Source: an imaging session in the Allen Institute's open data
# A visual cortex neuron that prefers intact films, fed by inputs that lose most of their film response when the mouse rests

One neuron near the top of a mouse's primary visual cortex was watched for 65 minutes, together with 25 of its excitatory inputs. The cell fired for particular scenes of a film. It barely answered a shuffled version of that film, or drifting stripes, although its synapses followed both. The synapses held a surprise of their own. While the mouse ran, they marked particular scenes with long bouts of glutamate release. Once it had sat still for some minutes, they went on releasing glutamate, but nine tenths of that film pattern was gone, leaving a weak and largely different one.

What reached this neuron therefore depended on the state of the animal, and what left it depended on how the picture unfolded in time. All measurements below come from this one cell. Results from other work and guesses are marked as such.

## The cell and the experiment

A pyramidal neuron in the upper cortical layers collects thousands of excitatory synapses, many from other cortical cells. Each can release glutamate when its own axon fires, so a dendrite carries a sample of what the surrounding circuit is saying. The cell body turns those messages, along with inhibition, into one stream of spikes.

This cell lay 116 µm deep in a 15-week-old male mouse. Its depth and spiny dendrites suggest a pyramidal neuron of upper layer 2/3. It carried a green glutamate sensor, iGluSnFR4f, which can detect the release of single vesicles (Aggarwal and colleagues, Nature Methods, 2025). A red calcium sensor, RCaMP3, reported its firing, probably bursts more than single spikes. Both were read about 200 times a second, at the cell body and on dendrites at two depths 15 µm apart.

The head-fixed mouse had no task and was free to run on a disc. It saw three clips from the film Touch of Evil, two short and one long, and shuffled versions of each, apparently the same frames in a fixed scrambled order. It also saw five minutes of "zebra noise", an artificial pattern of shifting stripes. Each movie played five times. Full-screen gratings drifted in eight directions, 20 times each. Glutamate rose about 65 milliseconds after a grating appeared, a normal delay for this pathway.

Of 84 candidate release sites, 25 had activity that came in runs and are treated here as inputs, a choice that favours bursty, visually driven synapses. All 25 responded repeatably to at least one movie. Only two of the other 59 clearly did, and many of those sites lay in straight rows beside the dendrite, as scanning artefacts would.

## The cell fired for intact films and seldom for shuffled ones

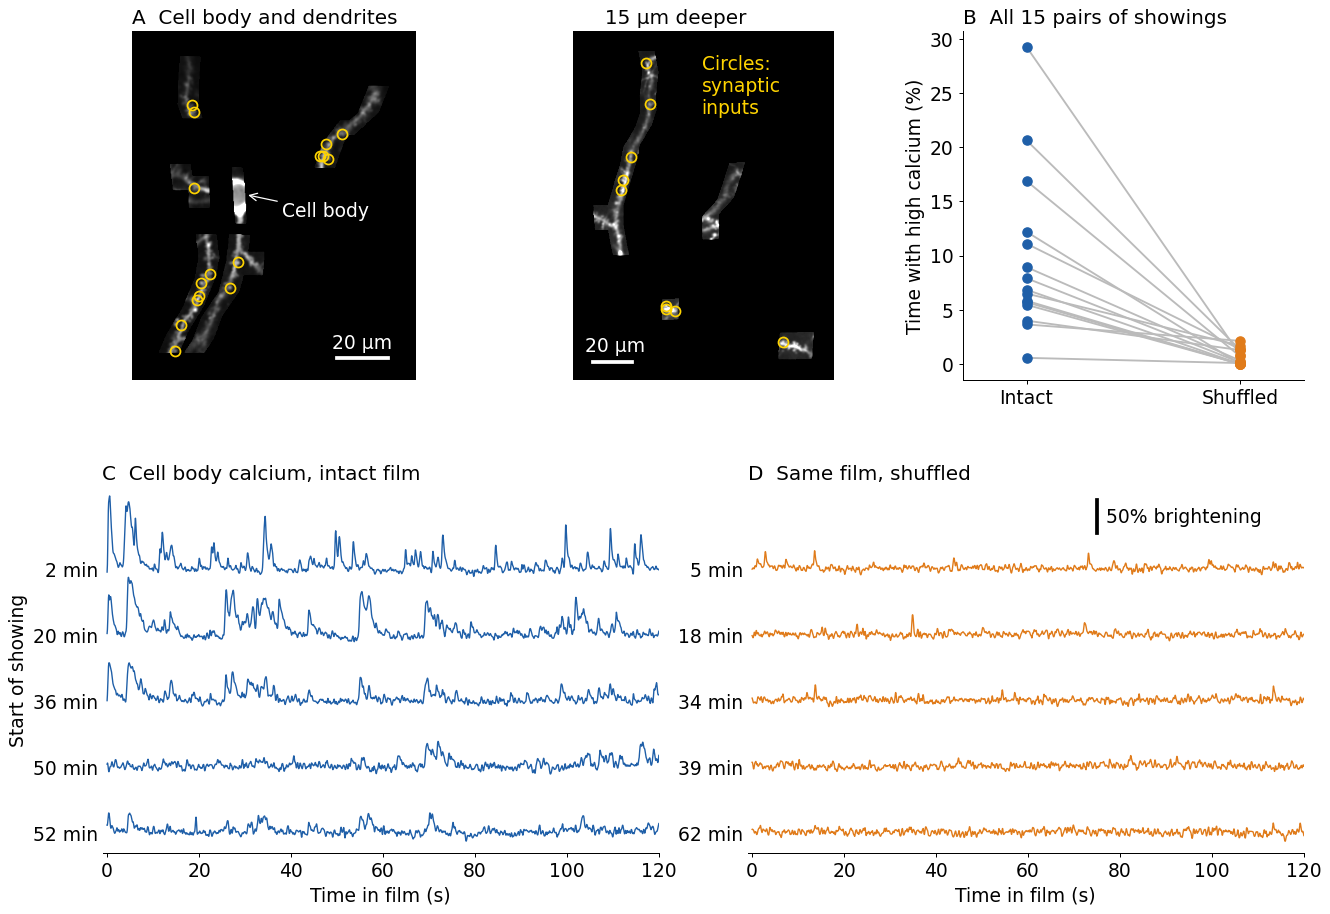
The cell body produced 217 clear calcium transients, with a median brightening of 24%. They came 6.9 times a minute during intact films, 2.6 during zebra noise, 1.1 during shuffled films and 0.6 during gratings. Calcium stayed high, meaning more than 15% above baseline, for 13% of the time in intact films and 0.7% in shuffled ones. The intact clip won in all 15 matched pairs of showings (panel B).

The cell picked out particular scenes and came back to them (panel C). Across the three showings of the long clip that included much running, its activity correlated at 0.45 to 0.72. Running did not create the preference: within running alone, calcium was high for 14% of the time in intact films and 0.6% in shuffled ones. Nor did the strong first four minutes. Without them, the rates were 5.4 and 1.1 transients a minute.

The cell also fired on a plain grey screen, 7.0 times a minute overall and 2.7 after the first four minutes, but only when the mouse was still. In 96 seconds of grey during running it gave no transient. In later stillness, grey matched the intact films at about five a minute, against 1.2 for shuffled films. Shuffled films may therefore hold the resting cell down, although most grey came just after a grating and could include rebounds.

In large electrical recordings, scrambling a film barely changed the strength of film tuning among responsive cells of this area, although fewer cells responded and their responses became much briefer (Purandare and Mehta, eLife, 2023). This neuron seems more dependent on continuity, though calcium could hide such brief responses. It need not recognise sequences. It may simply need the right picture to stay in place for long enough.

## Shuffling changed the timing of the input more than its amount

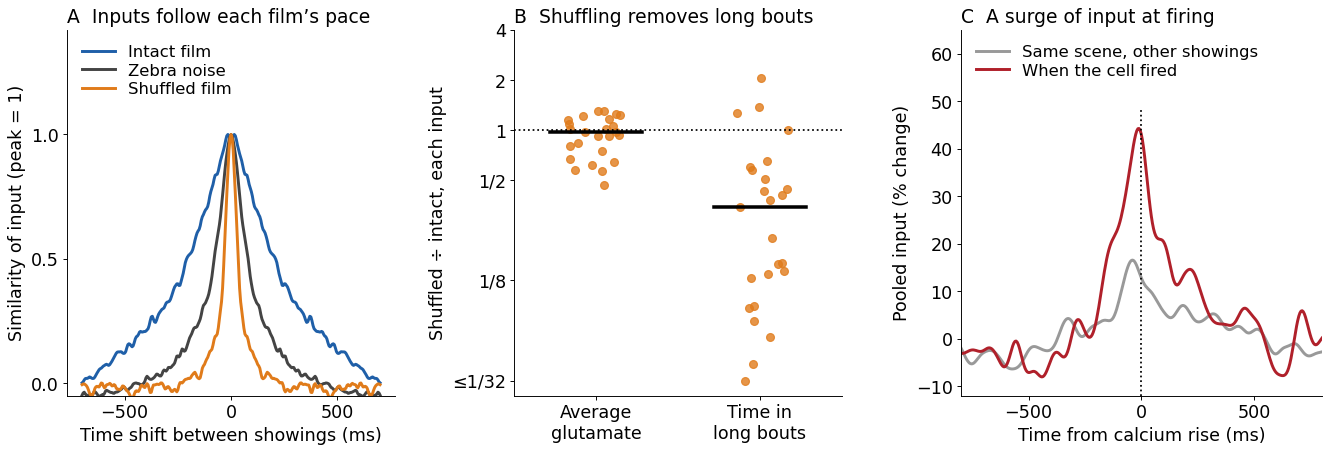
The synapses still followed shuffled films: 23 of the 25 responded repeatably to them. They did so less faithfully, with two running showings correlating at 0.15, against 0.35 for intact films. They also kept pace with whatever was shown (panel A). During running, the repeatable fluctuations in their release lasted about 415 milliseconds in intact films, 165 in zebra noise and 65 in shuffled films. The last figure is the length of two film frames.

Average glutamate was only 12% lower in shuffled than in intact films during running, and just 3% lower at the median input. Counting only the signal above the grey-screen level, the drop was a third. The larger loss was in long bouts, the half-second stretches that make up an input's busiest 1% of the session, typically over five times its usual level. Such bouts filled 2.6% of the time in intact films and 0.7% in shuffled ones. They became rarer at 21 of the 25 inputs (panel B).

Over the whole session, the median input showed 4.2 detectable events a second, with a range of 1.7 to 15, against about 0.5 at sites showing only noise.

The loss of long bouts suggests a mechanism, which remains a guess. Brief excitation may be cancelled by the inhibition that follows every abrupt change of picture. Excitation lasting hundreds of milliseconds could outlast that inhibition and recruit slow NMDA-receptor currents. The cell's ranking of the three kinds of movie does match the ranking of their input durations.

## Firing came with a brief surge shared by many inputs

Most of the time the inputs acted almost independently. The median correlation between two of them, over tenths of a second, was 0.02. In the 200 milliseconds around the start of a calcium transient, however, pooled input stood 34% above its surrounding level, and 17 of the 25 inputs rose on average by more than chance. The surge reached half its height about 90 milliseconds before the calcium rise and had fallen back to half within about 100 milliseconds after it. Sites that otherwise showed only noise also rose, by about 6%, so a little of the surge may be diffuse glutamate or a shared optical effect.

For transients during movies the surge was 32%, whereas the same scene on other showings raised input by 12% (panel C above). That gap came mainly from the still mouse. During running, the surge was 22% and the same scene on other running showings gave 16%, a difference within chance. In long rests, the surge was 46% and the same scene gave nothing. The cell thus seems to fire with scene-driven input during running, and often with the circuit's own spontaneous surges at rest.

The sampled inputs were still a poor guide to the output. Their best weighted sum predicted the cell's calcium in withheld stretches with a correlation of 0.26, against at most 0.05 by chance. It reproduced about a third of the difference between intact and shuffled films. The rest must lie in unseen synapses, inhibition, the cell's threshold and measurement noise. A plausible guess is that the cell fires when a modest rise is spread over very many synapses.

## In long rests, the inputs lost most of their film response

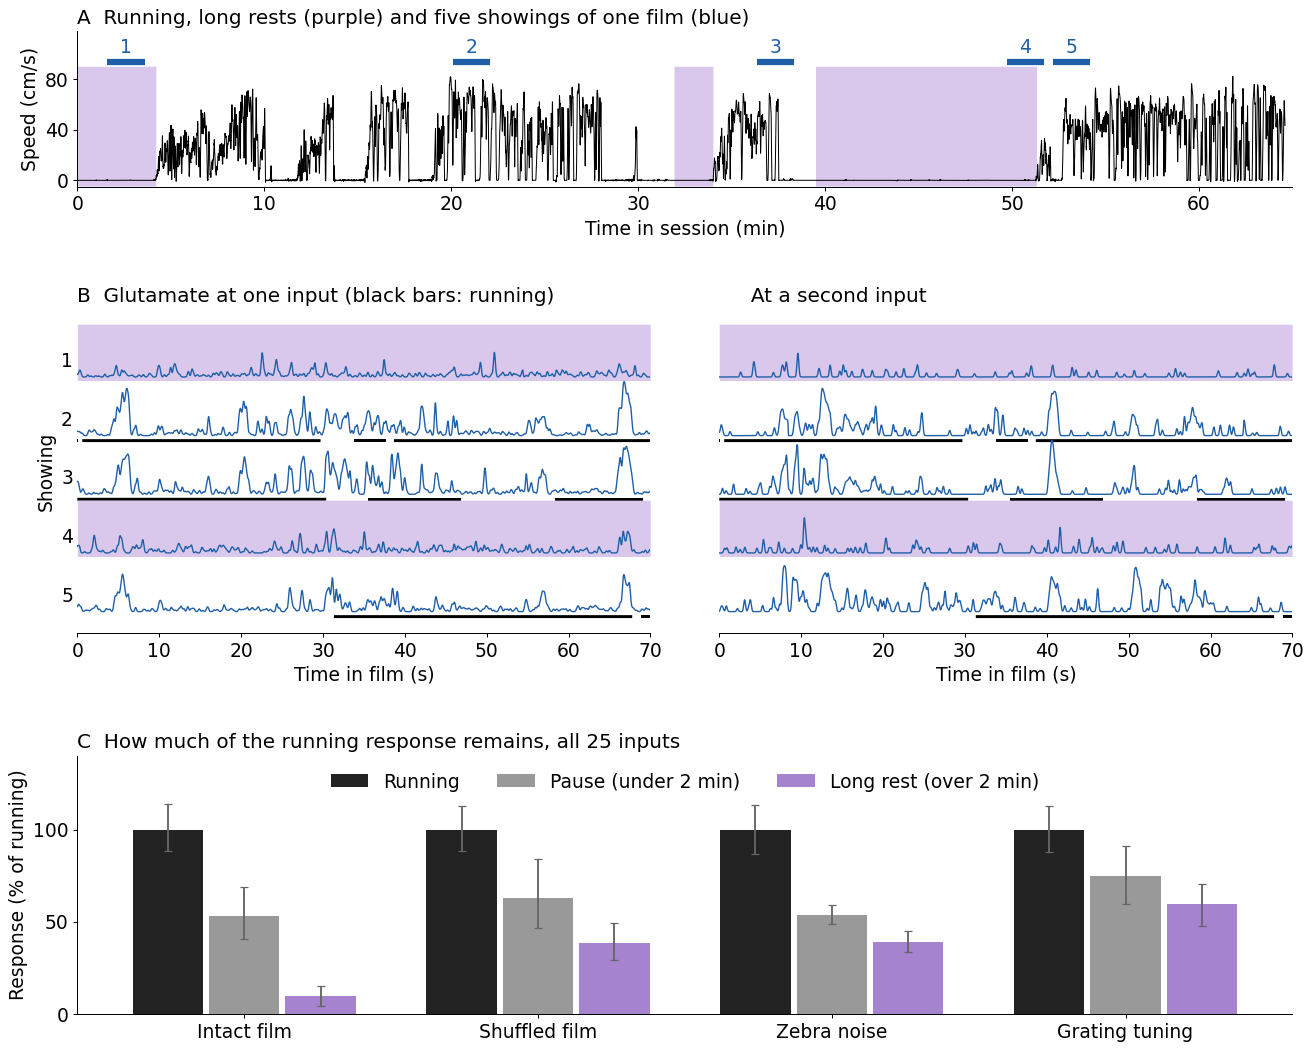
The mouse ran for 46% of the session, at a median of 43 centimetres a second. It spent 28% in three long rests, meaning the opening four minutes and all times more than two minutes after its last run (panel A). Panel B shows two striking inputs. Each gave large bouts at its own favourite scenes on the second, third and fifth showings. On the first and fourth, during rest, those bouts were weak or absent.

Across all inputs, the film pattern seen during running fell to 53% of its strength in shorter pauses. In long rests it fell to 10%, with a 95% interval of 5 to 16% (panel C). The loss came in two steps: a halving within seconds of stopping, and a deeper fall in long rests. Yet average glutamate during the films dropped by only 17%, since most of that signal is present even on grey.

The film had not vanished altogether. Two resting showings correlated at only 0.05, but that is well above chance. It amounts to a response about 30% as large as in running, much of it from three inputs, which only loosely resembled the running pattern (correlation about 0.3). Rest both weakened the response and changed it.

Other movies kept more of their running pattern in long rests: 38% for shuffled films and 39% for zebra noise. Of 16 inputs that responded well to both intact films and zebra noise, 15 lost more of the film. The difference may lie more in pattern than in size, since a brief stretch of zebra noise seen twice at rest also gave about 30%. Grating tuning kept 60%, but only 24% when the timing of the response counts too, as it does for the movies.

Several dull explanations fail. The eyes were not simply shut, since the longest rest contained a zebra response of 38%, between film showings at 14% and 8%. The dendrites had not left focus, since their baseline brightness differed by only about 4%. Novelty and fading cannot be the cause, since the pattern was absent, appeared, vanished and returned. Leaving out the opening rest still gives only 14%.

A shift of gaze could explain a changed pattern, though less easily the surviving zebra pattern or the fall in long bouts from 2.6% to 0.7% of the time. Gaze, a narrow pupil or drooping lids could all contribute, because no eye measurements were available.

The cell body agreed only in part. During films in the later rests its calcium was high for 6% of the time, against 14% during running, and on the fourth showing it missed its favourite opening scenes, though it answered a later one. But on the very first showing it fired vigorously, including at those scenes, while the sampled inputs carried only 3% of their running pattern. Other synapses, or the same ones in another pattern, must have been driving it.

Other work shows that running comes with sustained activity in the cortex's acetylcholine fibres (Reimer and colleagues, Nature Communications, 2016). In the visual thalamus, running raises firing but slightly lowers the repeatability of film responses (Spacek and colleagues, eLife, 2022), the opposite of the change here. A reasonable guess is that long bouts are built within cortex, by recurrent excitation that needs arousal. Abrupt or high-contrast stimuli could still force their usual pattern through a drowsy circuit, while slowly changing scenes could not.

## Gratings drove tuned inputs but not the cell

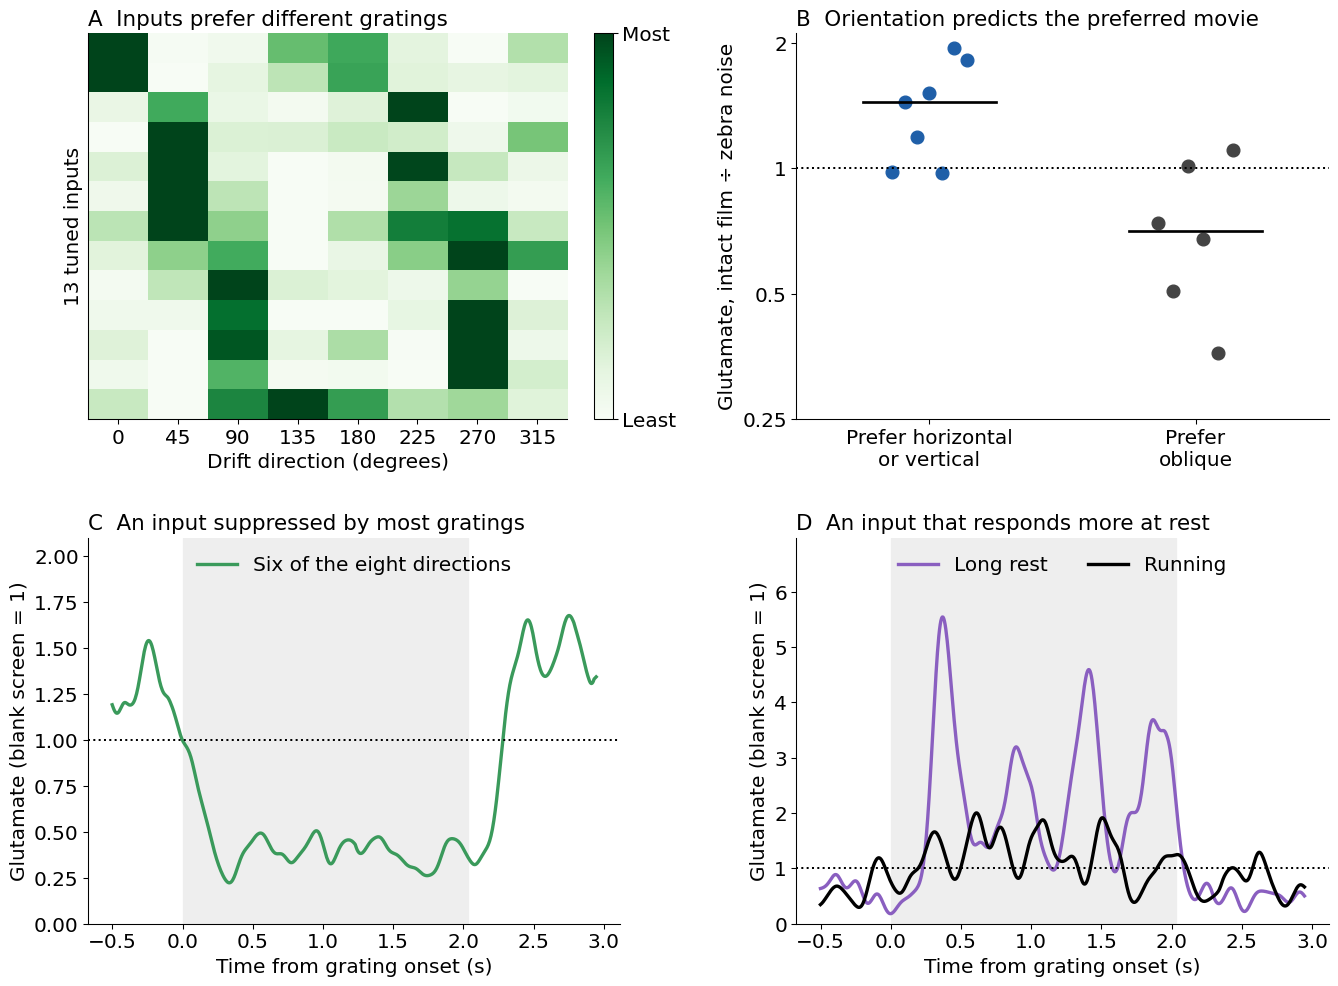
Thirteen inputs distinguished between grating directions, and together they covered all four stripe orientations (panel A). Five preferred one diagonal, one preferred the other, and seven preferred horizontal or vertical stripes. At least ten of the thirteen pulsed with the passing stripes twice a second, as the classical simple cells of visual cortex do. Such a mixture of preferences on one neuron is a standard finding.

The cell body showed no direction preference and produced just three transients in 160 gratings. Large gratings are known to recruit strong inhibition in the upper layers, which is a possible cause, although inhibition was not visible here and only one stripe width and speed were tried. Tested with these gratings alone, this neuron would have been called unresponsive.

An input's preferred orientation also predicted which movie drove it (panel B). The seven inputs preferring horizontal or vertical stripes gave a median of 1.44 times as much glutamate signal in intact films as in zebra noise. The six preferring diagonals gave 0.71 times as much. The split held within running alone, and for shuffled films too, so it probably reflects what the frames contain. The groups are small and the comparison was not planned (p = 0.014).

Natural scenes are known to be rich in horizontal and vertical edges (see Wiesbrock and colleagues, Frontiers in Cellular Neuroscience, 2022). If these clips share that bias, changing from noise to film changes which of the cell's synapses do the talking, with little change in the total.

## A few inputs broke the rules

One input was suppressed by six of the eight grating directions, falling to 41% of its blank-screen level (panel C above). After the grating ended it overshot to 152%. A second input did the same more mildly. The cell body showed something similar early on, when it was also firing freely on grey: 10 of the first 24 gratings were followed by a transient 0.6 to 0.9 seconds after they ended. Only 5 of the later 136 were. A circuit rebounding from inhibition could explain the behaviour of both the inputs and the cell.

Another input ran against the effect of rest (panel D). Its preferred gratings raised it to 2.4 times its blank-screen level during long rests, in early and late rests alike, but to only 1.3 times during running. Its weak zebra response was also undiminished at rest. Its parent neuron may be inhibited during running. Whatever the cause, rest changed the mix of inputs as well as their strength.

The most strongly coupled pair of inputs, with a correlation of 0.24, lay at different depths. They are unlikely to be one synapse seen twice or one branching axon, because one was sharply tuned to gratings and the other was not tuned at all. They may come from two cells of the same local assembly.

Neighbouring inputs were only a little more alike than distant ones. The movie responses of pairs 2.5 to 10 µm apart correlated at 0.10 on average, against 0.04 for pairs farther apart, and one pair supplied much of that difference.

## The inputs held up over the hour while the calcium signal faded

The tuned inputs did not adapt measurably over two seconds. Their preferred grating raised them 153% above baseline in the first second and 166% in the second. Nor did the inputs as a group run down over the hour. During running, their movie responses in successive thirds of the session were 84%, 118% and 107% of the session average. For intact films alone the last third was weaker, at 75%, so some habituation to the films remains possible.

The cell body's signal shrank steadily. One early scene of the long clip brightened it by 105% at 2 minutes, 89% at 20 minutes, 60% at 36 minutes and 31% at 52 minutes. This looks like habituation, but the calcium sensor was fading too. Baseline red light fell by 43%, or by roughly two thirds after allowing for green light leaking into the red measurement. The glutamate sensor at the synapses dimmed by only 4%. Bleaching could therefore account for much of the decline, and for some of the lost rebounds after gratings.

Bleaching cannot explain the fourth showing. At 50 minutes, with the mouse at rest, that same scene produced only 10%, close to the noise. Two and a half minutes later, just after the mouse had run again, the scene drove the cell once more, and the film pattern was back at its synapses at about half strength.

